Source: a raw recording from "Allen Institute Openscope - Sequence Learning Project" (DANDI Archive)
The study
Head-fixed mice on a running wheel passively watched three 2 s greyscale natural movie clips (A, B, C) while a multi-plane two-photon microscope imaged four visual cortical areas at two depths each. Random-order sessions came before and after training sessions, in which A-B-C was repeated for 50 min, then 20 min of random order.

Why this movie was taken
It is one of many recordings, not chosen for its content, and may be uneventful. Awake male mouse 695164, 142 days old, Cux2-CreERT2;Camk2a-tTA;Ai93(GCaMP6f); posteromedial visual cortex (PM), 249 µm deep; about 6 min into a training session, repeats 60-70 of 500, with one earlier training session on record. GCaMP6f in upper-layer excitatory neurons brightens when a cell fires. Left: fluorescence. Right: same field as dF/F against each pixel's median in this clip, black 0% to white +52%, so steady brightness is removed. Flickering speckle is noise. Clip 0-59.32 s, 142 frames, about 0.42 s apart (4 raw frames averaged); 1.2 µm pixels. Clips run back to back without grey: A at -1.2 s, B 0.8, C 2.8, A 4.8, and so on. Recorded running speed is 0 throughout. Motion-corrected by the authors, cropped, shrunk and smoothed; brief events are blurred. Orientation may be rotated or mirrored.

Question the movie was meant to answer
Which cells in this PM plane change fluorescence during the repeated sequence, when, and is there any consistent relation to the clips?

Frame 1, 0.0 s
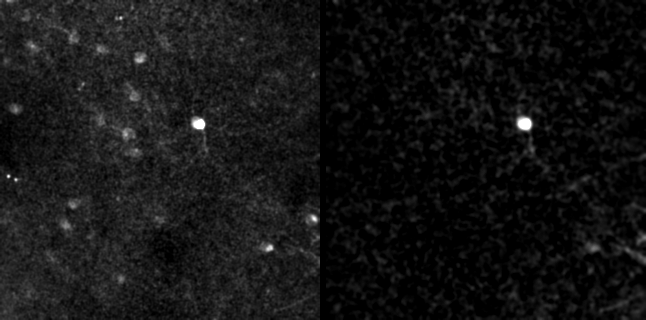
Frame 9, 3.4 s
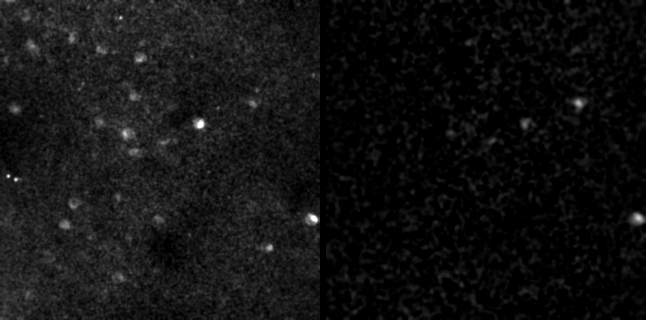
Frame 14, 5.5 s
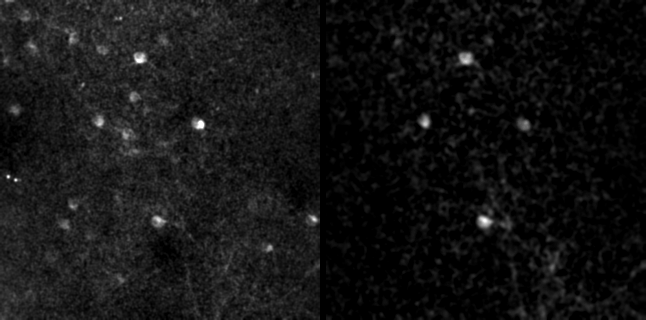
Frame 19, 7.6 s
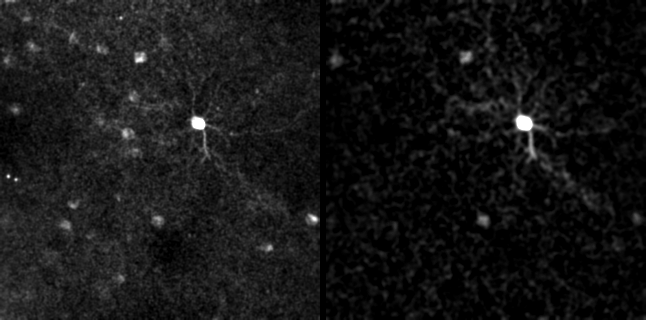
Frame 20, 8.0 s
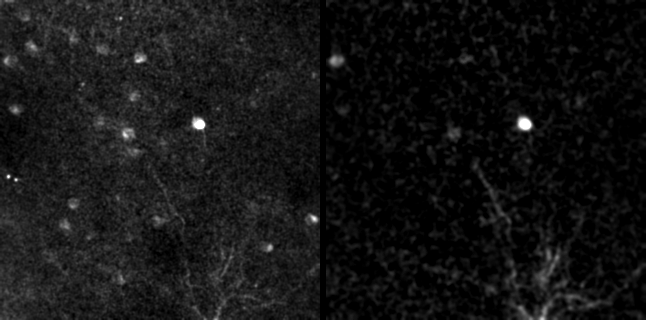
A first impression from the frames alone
One PM neuron prefers clip A within the fixed A-B-C loop. Seen: this cell is raised or saturated in As at 0.4-0.8, 5.5-6.7, 10.9-12.6, 41.7-42.5, 47.5-48.8 and 53.0-54.7 s, with fewer events elsewhere (7.6, 39.1, 50.9 s). The earlier summary reports that the preference survives shifted-pass testing with correction (p about 0.001). Inference: it may be tuned to A's content, to sequence position or to what precedes A. Onset varies from about the switch to more than 1 s into A, so a single feature at a fixed time is unlikely to be the only trigger.

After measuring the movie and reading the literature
One neuron favours clip A on three days
One nerve cell in one mouse's visual cortex was more active around a particular two-second film clip in three one-minute excerpts from different days, following 15 of 25 showings compared with 14 of 59 showings of anything else, and in the excerpt with shuffled clips it still tended to follow that clip, in 4 of 7 showings.

This is one cell in one mouse, in three one-minute excerpts. What causes its activity could not be tested: stimulus frames, gaze, pupil, the other 490 repeats and this session's own random block were not available.

The cell lies 106 µm from the bright central neuron. In the main excerpt its mean dF/F was 0.19 in A, 0.11 in B and 0.02 in C. Activity centres 0.8-2.8 s after A starts, so much of it falls in B. Counted as yes or no it is unimpressive: 6 of 9 A windows against 3 of 10 for B and 4 of 9 for C; at a higher threshold 3 of 9, 2 of 10 and 4 of 9; within strict clip limits B wins, 6 of 10 against 5 of 9. A clip-label test gives p = 0.08. The preference shows in size and phase: any-phase p = 0.0005, capped p = 0.00075, p = 0.0007 whichever pass is dropped. Motion, brightness and other cells do not account for it.

The same cell was re-found in two other movies of this mouse. Three days earlier it was active after 5 of 9 As, 2 of 9 Bs and 3 of 10 Cs (preset p = 0.003; any-phase p = 0.035 to 0.059). One day later, in random order, it was active after 4 of 7 As, 1 of 9 greys, 1 of 8 Cs and 0 of 4 Bs (p = 0.004; 0.002-0.013 dropping any one A; 0.058 dropping both early events). Those four As followed grey, grey, A and C. Pooled, 15 of 25 As against 14 of 59 other items. A fixed position in the loop is therefore not needed, which narrows the first reader's three options.

Against this: in random order there was no excess while A was on screen (p = 0.48), a test open to any clip gives 0.06, and an automated survey did not flag the cell there or on day 139. Late content and A's disappearance cannot be told apart.

Processing: averaging four frames (0.42 s) blurs onsets but shifting the clock by that much keeps p at 0.0043 or lower in main and 0.016 or lower on day 139. The background-subtracted panel was not used for the numbers. Excerpting is the larger risk: about 10 of 500 repeats are seen. A single plane cannot create a clip lock.

Onset seemed earlier in fixed than random order (0.74 against 1.9 s, 5 and 4 events, p = 0.03), too thin to claim. Sparse, time-fixed movie episodes with variable gain are known in V1 (PMC8397750), and order-tolerant movie tuning in AM-PM (PMC10619982). This is another case of that kind.

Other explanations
1. Chance alignment of bursts. For: few strong passes, weak yes/no counts, post hoc window. Against: drop-one and capped tests, two further days. About 15%.
2. Response to A's disappearance rather than its late content. For: random-order events start 1.8-2.1 s after onset. Against: main bursts start 0.5-0.7 s after onset. Untested separately; about 25%, overlapping the main explanation.
3. Sequence position or the C-to-A change as sole cause. Against: of the 4 random A showings with events, A came after grey (2), A (1) and C (1), and was followed by grey (3) or C (1). About 5%; a modulating role is not excluded.
4. Response to the start of B. Against: 0 of 4 random Bs, none following A. Only four trials, so weak; about 5%.
5. Gaze, pupil or arousal tied to A. Not testable. Running does not track the cell (-0.01 in both movies), and almost no other matched cell shares the lock in all movies. About 10%.
6. Motion, brightness, neighbouring processes, wrong cell matched across days. Very unlikely (three ROI placements give p = 0.003-0.005).

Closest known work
Nearest: PMC8397750 (opened in passages). Mouse V1 L2/3 cells fire in sparse episodes fixed in time within a repeated natural movie, stable in time but variable in gain over weeks. Same: sparse, time-locked, variable strength, same cell over days. Differs: V1, one movie, clip order not shuffled. 
PMC10619982 (opened in passages): 97% of LGN, V1 and AM-PM cells tuned to movie segments, also when immobile; cortical selectivity survives frame scrambling. Differs: no same cell followed across days; AM-PM lag 91 ms.
PMC8397766 (opened in passages): natural-movie peaks in V1 appear and vanish across sessions.
PMC10849505 (opened in passages): sequence training in V1 L2/3 shifts response timing; no significant substitution errors.
PMC12696618 (opened in passages): sequence training changes evoked timing in anterior cingulate through familiarity, not expectation.
Left as new: only one PM cell's clip preference surviving a change from fixed to random order across three days.

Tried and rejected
Clip-label test without lag (p = 0.08 exact, 0.35 sampled). Rise-event counts: main A 3 of 10, B 1 of 10, C 4 of 10; day 139 A 4, B 2, C 3 of 10; random A 4 of 8, grey 1 of 10, C 1 of 8, B 0 of 4. Only the random movie is clearly in favour. Automated survey: p<.005 in main 3 of 35 ROIs, day 139 1 of 77, random PM 2 of 29, AM 0 of 68, V1 random 8 of 84; the method finds clip-tuned cells, but this cell was not flagged at p<.02 in either other PM movie. Other main ROIs at p = 0.001 (two weak ones, other phases) show such values are not unique. Of 18 other hand-placed cells, a few reach p<.01 in one movie only. First registration script failed, redone in a check. My first report said random events were followed by A; corrected: grey in 3, C in 1.

